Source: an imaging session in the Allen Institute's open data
# One film, two versions: upper visual cortex in a mouse that keeps stopping

This mouse ran about 1.2 km in 76 minutes of watching films, and stopped 149 times along the way. One film was shown 20 times, so its visual cortex met the same scenes sometimes at a sprint and sometimes at a standstill.

Running is usually described as turning up the volume of visual cortex. Here it also changed which cells answered a scene, either by acting on the visual pathway or by shifting the eyes, and that change reversed within about a second when the mouse stopped. The influence went the other way too, because particular scenes made the mouse brake. Meanwhile eight cells did the opposite of their neighbours, firing when the film left the others quiet.

## The circuit and the experiment

Layer 2/3 of primary visual cortex receives visual input from layer 4 and the thalamus, and passes it on to deeper layers and higher visual areas. Its excitatory pyramidal cells fire rarely and selectively, under strong local inhibition. Their dendrites reach up into layer 1, where feedback from other areas and signals about arousal arrive.

In this 97-day-old female, excitatory cells expressing the upper-layer gene Cux2 carried the calcium indicator GCaMP6f. A two-photon microscope followed a block of cortex 400 µm wide at eight depths, from 75 to 250 µm, 9.5 times a second. Of 675 distinct cell bodies, 572 were active enough to study. "Activity" below means clear calcium transients, weighted by their size. They probably reflect bursts and miss many single spikes.

The head-fixed mouse stood on a freely turning disc, with no task or reward. It saw 28 films once each, then 20 consecutive showings of an 81-second film, then 27 more films once each. It ran for 52% of the session, typically at 52 cm/s. It alternated between running and pausing through the first 16 showings and rested through the last four. Neither the pictures nor eye measurements were available. All measurements come from this one session, and the mechanisms offered are interpretations.

## Each cell speaks for a few seconds of film

The median cell produced 1.3 transients a minute, and on average 2.6% of cells were active at any moment. That rare activity was well timed: 520 cells (91%) followed the repeated film more consistently than chance. A typical one packed half of its activity into just 1.5 of the 81 seconds.

Single cells were unreliable, answering their best scene on only 46% of other showings. Together they were precise. One second of population activity identified the correct second of the film 81% of the time, against 1.2% by chance. A random hundred cells managed 47%.

Cells rarely shared scenes. The average correlation between two cells' film responses was 0.01, and it was hardly different for cells lying one above the other. This is the familiar sparse, intermingled code of mouse cortex, probably produced by selective inputs and inhibition that lets only the best-driven cells fire.

## Running changes which cells answer a scene

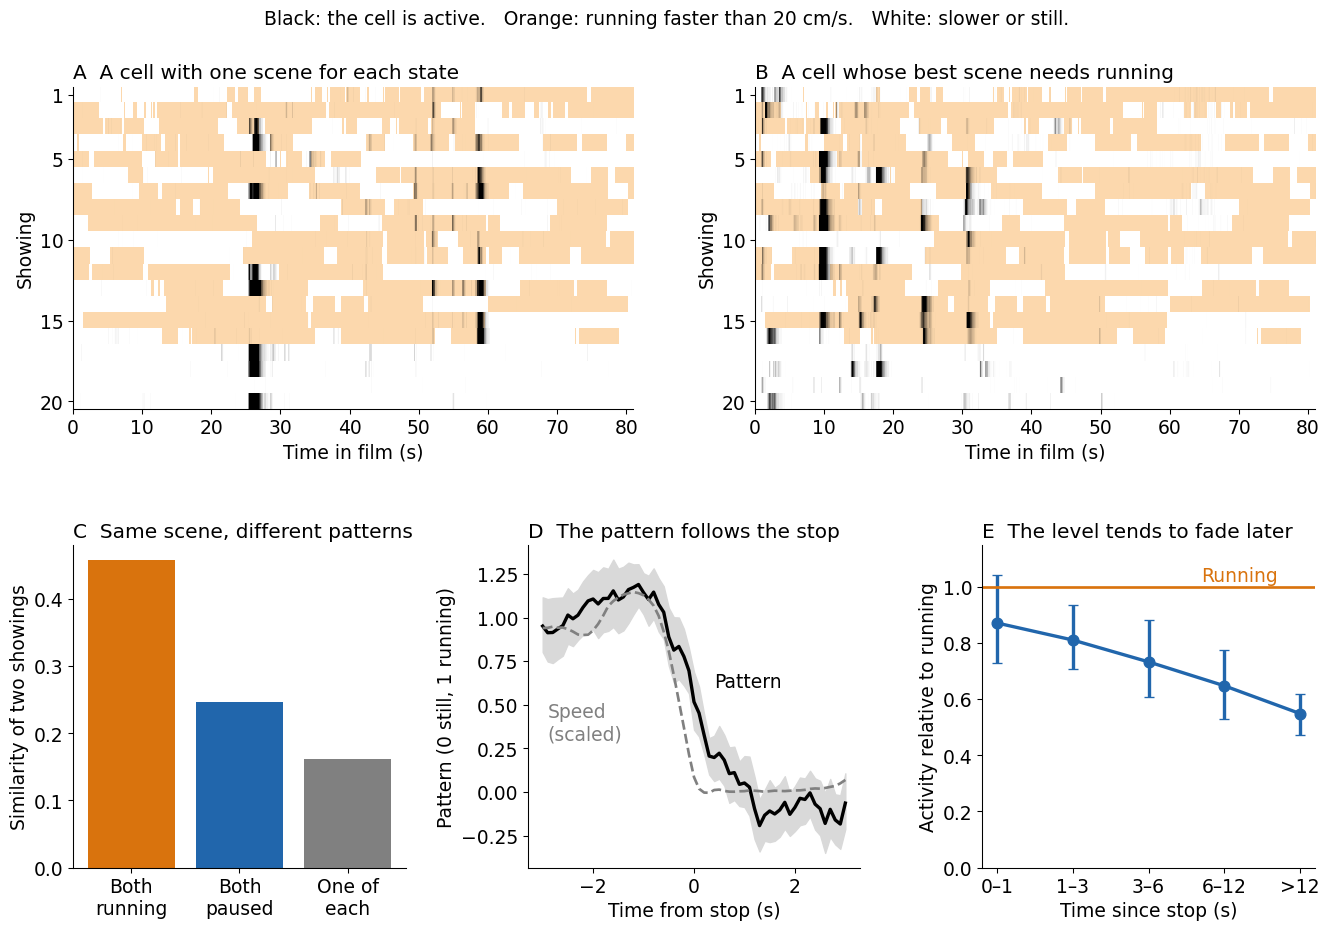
The cell in panel A has one scene for each state. It answered a scene 26 seconds into the film on 7 of 9 showings when the mouse was still or moving slowly, and on only 1 of 11 when it was moving faster. It answered a scene at 58 seconds on 9 of 10 showings at high speed, and on none of the other 10. No single volume setting can produce both results.

That cell is a picked example, but the population's pattern also changed (panel C). When the mouse ran through the same half-second on two showings, the two patterns of active cells correlated at 0.45. When it paused both times, they correlated at 0.25. When it ran once and paused once, the figure was 0.16. Unrelated scenes gave about zero.

If stillness merely gave a noisier copy of the running pattern, the mixed comparison should have been about 0.33. Allowing for noise, the two versions of a scene therefore correlate at only 0.48. Evening out each cell's overall preference for running or stillness raised this only to 0.60.

The running version was the clearer one. With equal numbers of examples, running activity identified the second of film 90% of the time and still activity 58%. There were 126 cells with a dependable response only during running, and 13 with one only during stillness. Stillness was a loose family of patterns: during the long final rest, two showings resembled each other (0.17) no more than they resembled a running one (0.19).

The code was not wholly rewritten, however. Patterns learned from running identified the second of film in a still mouse 49% of the time. Of 215 cells dependable in both states, most kept much the same favourite scenes (median agreement 0.81, allowing for noise), and only 34 fell below 0.5.

Movement of the brain under the microscope is an unlikely cause. The resting brightness of a cell, relative to its surroundings, changed by a median of 0.8% between states, whereas a transient roughly doubled the signal. The steadiest half of the cells showed the same split between patterns. So did showings only a few minutes apart, which excludes slow drift.

Other work offers two mechanisms. Running weakens the suppression that a cell receives from the surrounding parts of an image (Ayaz and colleagues, 2013), so a scene that silences a cell at rest could drive it during a run. Arousal also alters the output of the retina itself (Schröder and colleagues, 2020). A plainer possibility is that this mouse's eyes took up one position while running and various others when still, so that each cell saw a different part of the picture. That would give different and less repeatable patterns at rest, and this session cannot rule it out.

## The pattern switches within about a second of a stop

Across 32 clean stops, the population went from 80% to 20% of the way between its still and running patterns in about 0.6 seconds (95% interval 0.4–1.3; panel D above). The disc itself took 0.4 seconds to slow by as much, and the pattern crossed its midpoint 0.3 seconds after the disc had reached half speed. Across 32 starts the change took a little over a second, as the mouse gathered pace. The running pattern was half developed at 10–25 cm/s, nearly complete at 25–40 cm/s, and changed little at higher speeds.

The amount of activity seemed to fall more slowly (panel E; bars are 95% intervals). In the first three seconds of a pause, cells still produced 83% of their running activity for the same scenes. After six seconds they produced 61%, and during the long final rest 54%. This slow fade is less certain than the fast switch. It appeared in 11 of 15 long pauses (p = 0.06), and in only 14 of 23 during the films shown once, where scenes cannot be matched.

The pattern gave no early warning of the mouse's next move. It remained fully in its running form until braking began, and in its still form until the last half-second before a start, when the disc was already stirring. Overall activity did tend to rise, by about 30%, in the two seconds before starts from longer pauses, perhaps as arousal built up.

If the fade is real, the two timescales suggest two causes. Acetylcholine-releasing axons in cortex stay active during walking and quieten slowly afterwards, along with the pupil (Reimer and colleagues, 2016). They could account for the lingering level. The pattern seems too quick for that. My guess is that it follows something tied directly to the movement, such as motor input to cortex or the posture of the eyes.

## The top of the layer gains most from running

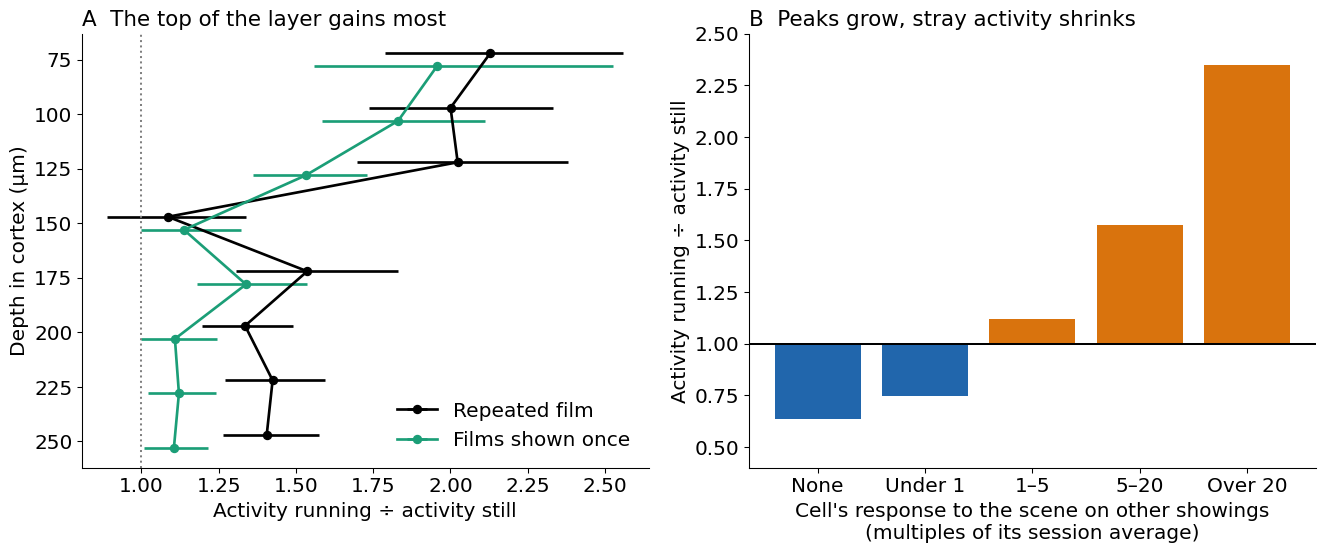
For matched scenes, cells were 1.5 times as active during running as during pauses (95% interval 1.4–1.6), and produced 1.35 times as many transients. This average hides opposing groups. Running significantly raised activity in 203 cells (35%) and lowered it in 63 (11%), where chance would give about 14 of each. About four in five of these cells kept the same preference during the films shown once, so it largely belongs to the cell and carries over to other scenes.

Depth mattered (panel A; bars are standard errors across cells). The 142 cells at 75–125 µm together doubled their activity during running, while the 430 cells at 150–250 µm gained a factor of 1.36 (p = 0.003 for the difference). The films shown once repeated the result, at 1.72 against 1.16. The difference also held among cells of similar signal quality or similar activity.

Cells boosted by running were about equally common at both levels, at 38% and 35%. What the top of the layer lacked was cells that running suppressed: they made up 3.5% there and 13% deeper down.

Running also favoured strong responses (panel B). Cells were 2.3 times as active at their strongest scenes. At scenes they otherwise ignored, their stray activity fell by 36%. This partly reflects how much more repeatable the running responses were, and scenes picked for driving a cell well during stillness gained nothing (a factor of 0.9).

The structure and inputs of layer 2/3 cells are known to vary with depth (Weiler and colleagues, 2022). Running recruits several classes of inhibitory cell, including VIP cells, which inhibit other inhibitory cells, and the somatostatin and parvalbumin cells that inhibit pyramidal cells (Pakan and colleagues, 2016). One possible reading is that release from inhibition dominates near the surface, while deeper cells receive more of the added inhibition. No inhibitory cells were recorded to test this.

## Eight cells fire when the rest fall quiet

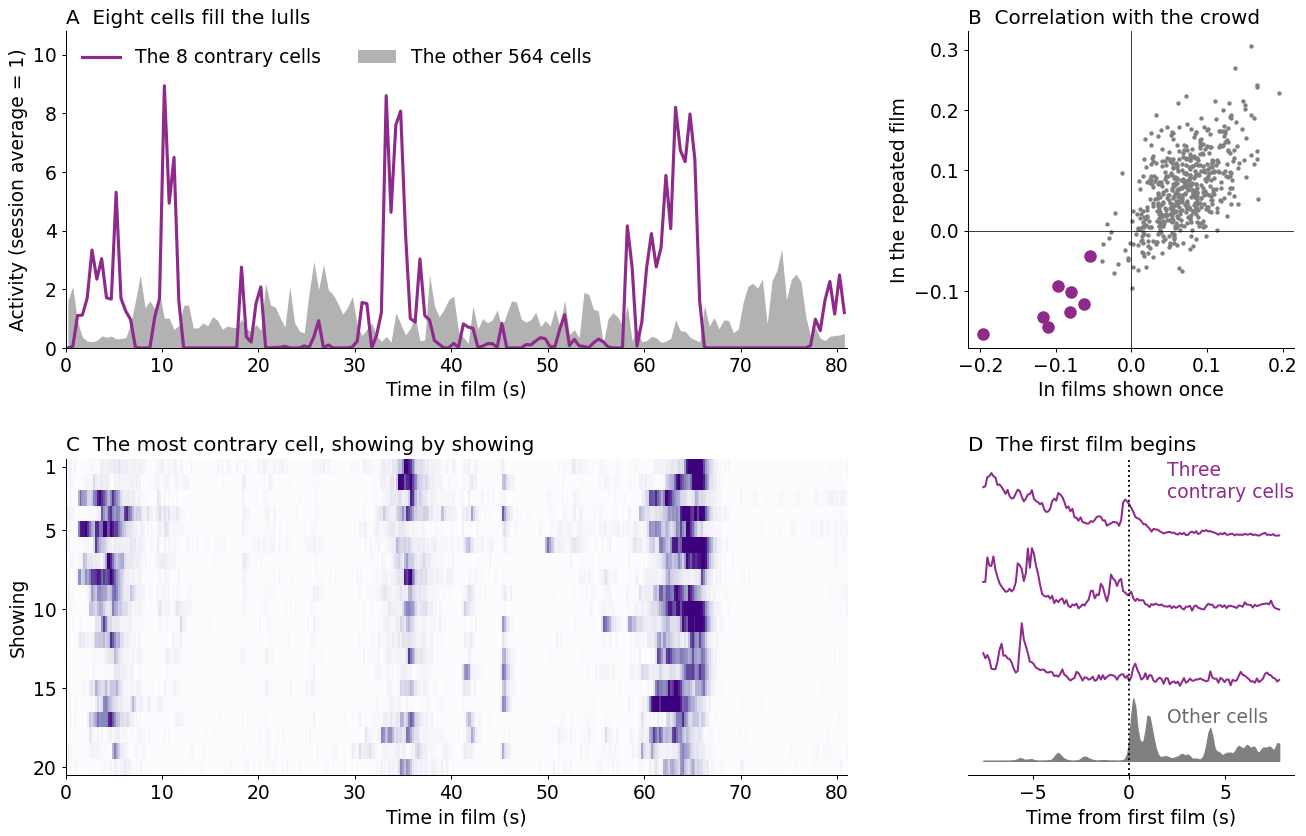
Most cells rose and fell with the crowd: during the films shown once, 433 were significantly correlated with the summed activity of the others. Eight cells, 1.4% of the population, were significantly anticorrelated with it. All eight remained so in the repeated film, which played no part in choosing them (panel B).

The repeated film had dependable lulls. In its quietest quarter, the other cells were about one sixth as active as in its busiest quarter. The eight contrary cells were 12 times more active in the quiet quarter than in the busy one. They supplied 27% of the summed calcium signal in the lulls (16% of the transients) and 0.8% in the busy passages. Three of them were among the half-dozen busiest cells recorded, active for 14–18% of the session against a median of 2%.

They were scattered from 100 to 250 µm deep and across the field, yet they tended to fire together. Their mutual correlation was 0.10, against 0.006 for an average pair. They were not simply cells of rest: their preference for lulls was 20-fold during running and 8-fold during stillness. It was also visible in the raw fluorescence of all eight, so the removal of background glow did not create it.

The only time without a film was the 7.6 seconds before the first one, presumably a blank screen, and it resembled a lull. The other cells idled at a quarter of their average activity, and only 6% of them fired, against 16% in an equal stretch of film. Four of the eight contrary cells fired, close to their usual three. When the film began, the running mouse stopped dead, the population leapt to eight times its average over the first second, and the contrary cells produced no new transients (panel D shows the fading fluorescence of three). This is a single brief episode, but it suggests that what looks like spontaneous activity and what fills the lulls of a film come partly from the same few cells.

They resemble "suppressed-by-contrast" neurons, which make up 1–5% of cells in studies of the visual pathway. In mouse visual cortex many such cells are inhibitory VIP neurons, and the layer 2/3 pyramidal population also favours low contrast during running (Millman and colleagues, 2020). The cells here are presumably excitatory, given their genetic label. They may have a steady drive that is normally masked by inhibition recruited by their neighbours. If so, the layer sends an active signal even when little in the scene excites it. Without the pictures, it remains a guess that the lulls were low in contrast or motion.

## Particular scenes make the mouse brake

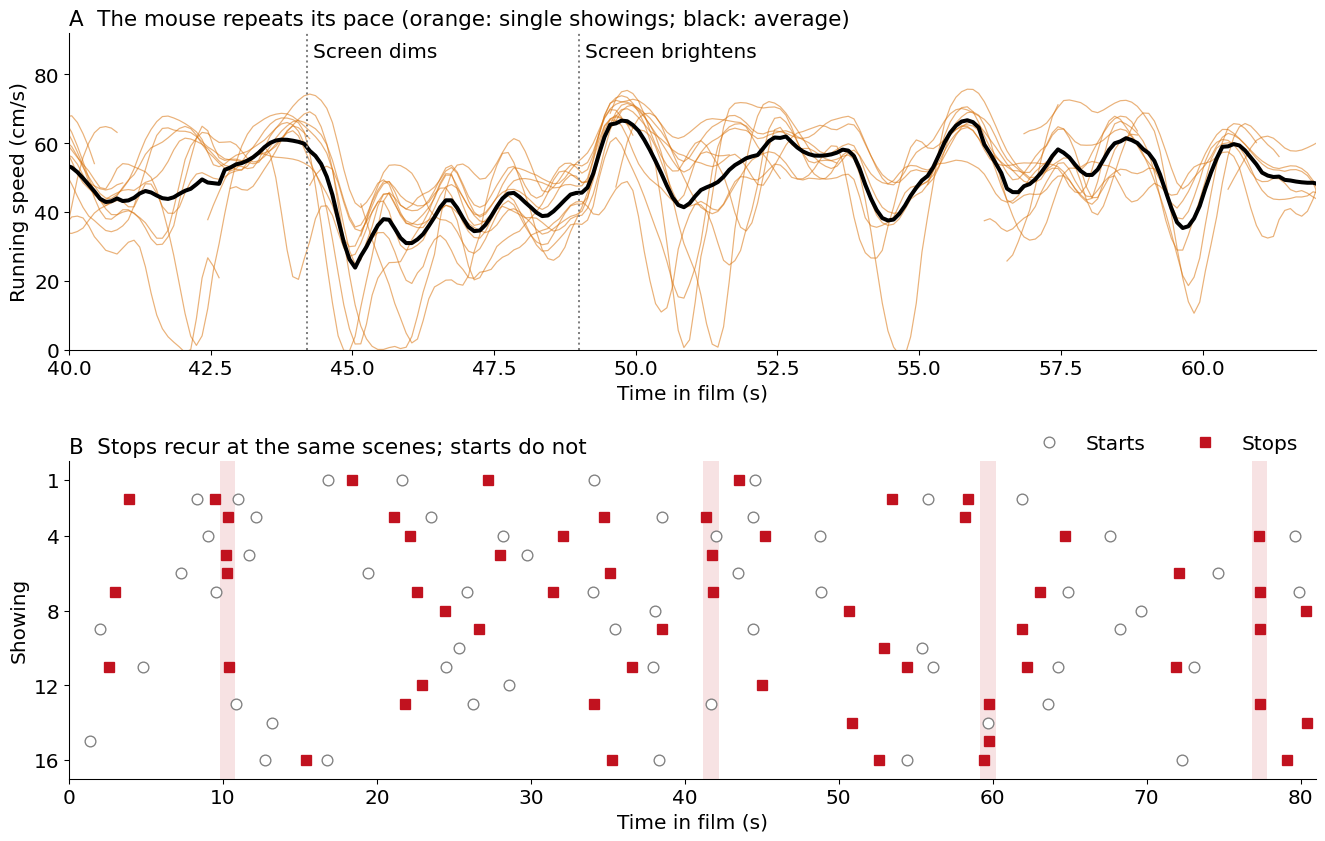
Nothing required the mouse to respond to the screen, yet it repeated its changes of pace from one showing to the next. Within running bouts, its speed on one showing correlated at 0.34 with its average speed at the same moments on the others. None of 1,000 comparisons with shifted timing exceeded 0.16.

The clearest passage is in panel A. Stray screen light reaching the microscope shows that the picture dimmed at 44 seconds and brightened at 49. Within a second of the dimming, average speed fell from 58 to 24 cm/s. After the brightening it rose from 45 to 66 cm/s, increasing on all 11 showings on which the mouse was running. Brightness predicted speed only weakly across the film as a whole, so other features of these moments may matter more.

Full stops also recurred at particular scenes (panel B). Among 57 stops, 33 pairs from different showings fell within half a second of the same point in the film, against 18 expected by chance (p = 0.002). Four stops, spread over 12 minutes, landed within a tenth of a second of the same point. The 57 starts showed no detectable clustering, with 20 pairs against 19 expected. Most stops were still scattered, so the film was only one influence among several.

The overall activity of these cells does not appear to be the brake. Scenes that preceded stops drove them no more or less than other scenes. During the films shown once, no surge preceded a stop either. A visual pathway through the midbrain, or a small subset of cortical cells, could interrupt running, while the decision to start may arise more internally. Either way, stimulus and behaviour were not independent, even in passive viewing.

## The pattern drifts but does not wear out

Sixteen showings did not tire the cells. During running, the first showing evoked 1.06 times the activity of the others, and the sixteenth 1.10 times. A cell's unusually large or small response on one showing said almost nothing about its response 81 seconds later (correlation 0.05). Activity did drop in the last four showings, which could be mistaken for habituation. But the mouse had stopped running by then, and its activity was close to that of earlier long pauses. When it ran again during later films, activity recovered.

The pattern did move slowly. Running patterns correlated at 0.49 when one or two showings apart, and at 0.37 when ten or more apart, a gap of at least 13 minutes. Much of the change involved the first three showings and the sixteenth; among the rest, similarity fell only from 0.53 to 0.48 at gaps of six or more. Some of the drift is probably optical, because cells whose resting brightness changed also changed in apparent response size (correlation 0.49). Yet the 47 dependable cells with the steadiest brightness also altered the balance among their scenes. Their response profiles agreed at 0.70 within a period and 0.63 between early and late periods.

Over weeks, individual film responses within one cell are known to wax and wane separately while keeping their timing (Xia and colleagues, 2021). The small change here could be the start of that process, or a slow change in arousal or gaze that owes nothing to repetition. It was modest beside the effect of behaviour. A quarter of an hour lowered the similarity between two responses to a scene by about a quarter, whereas stopping lowered it by nearly two thirds.

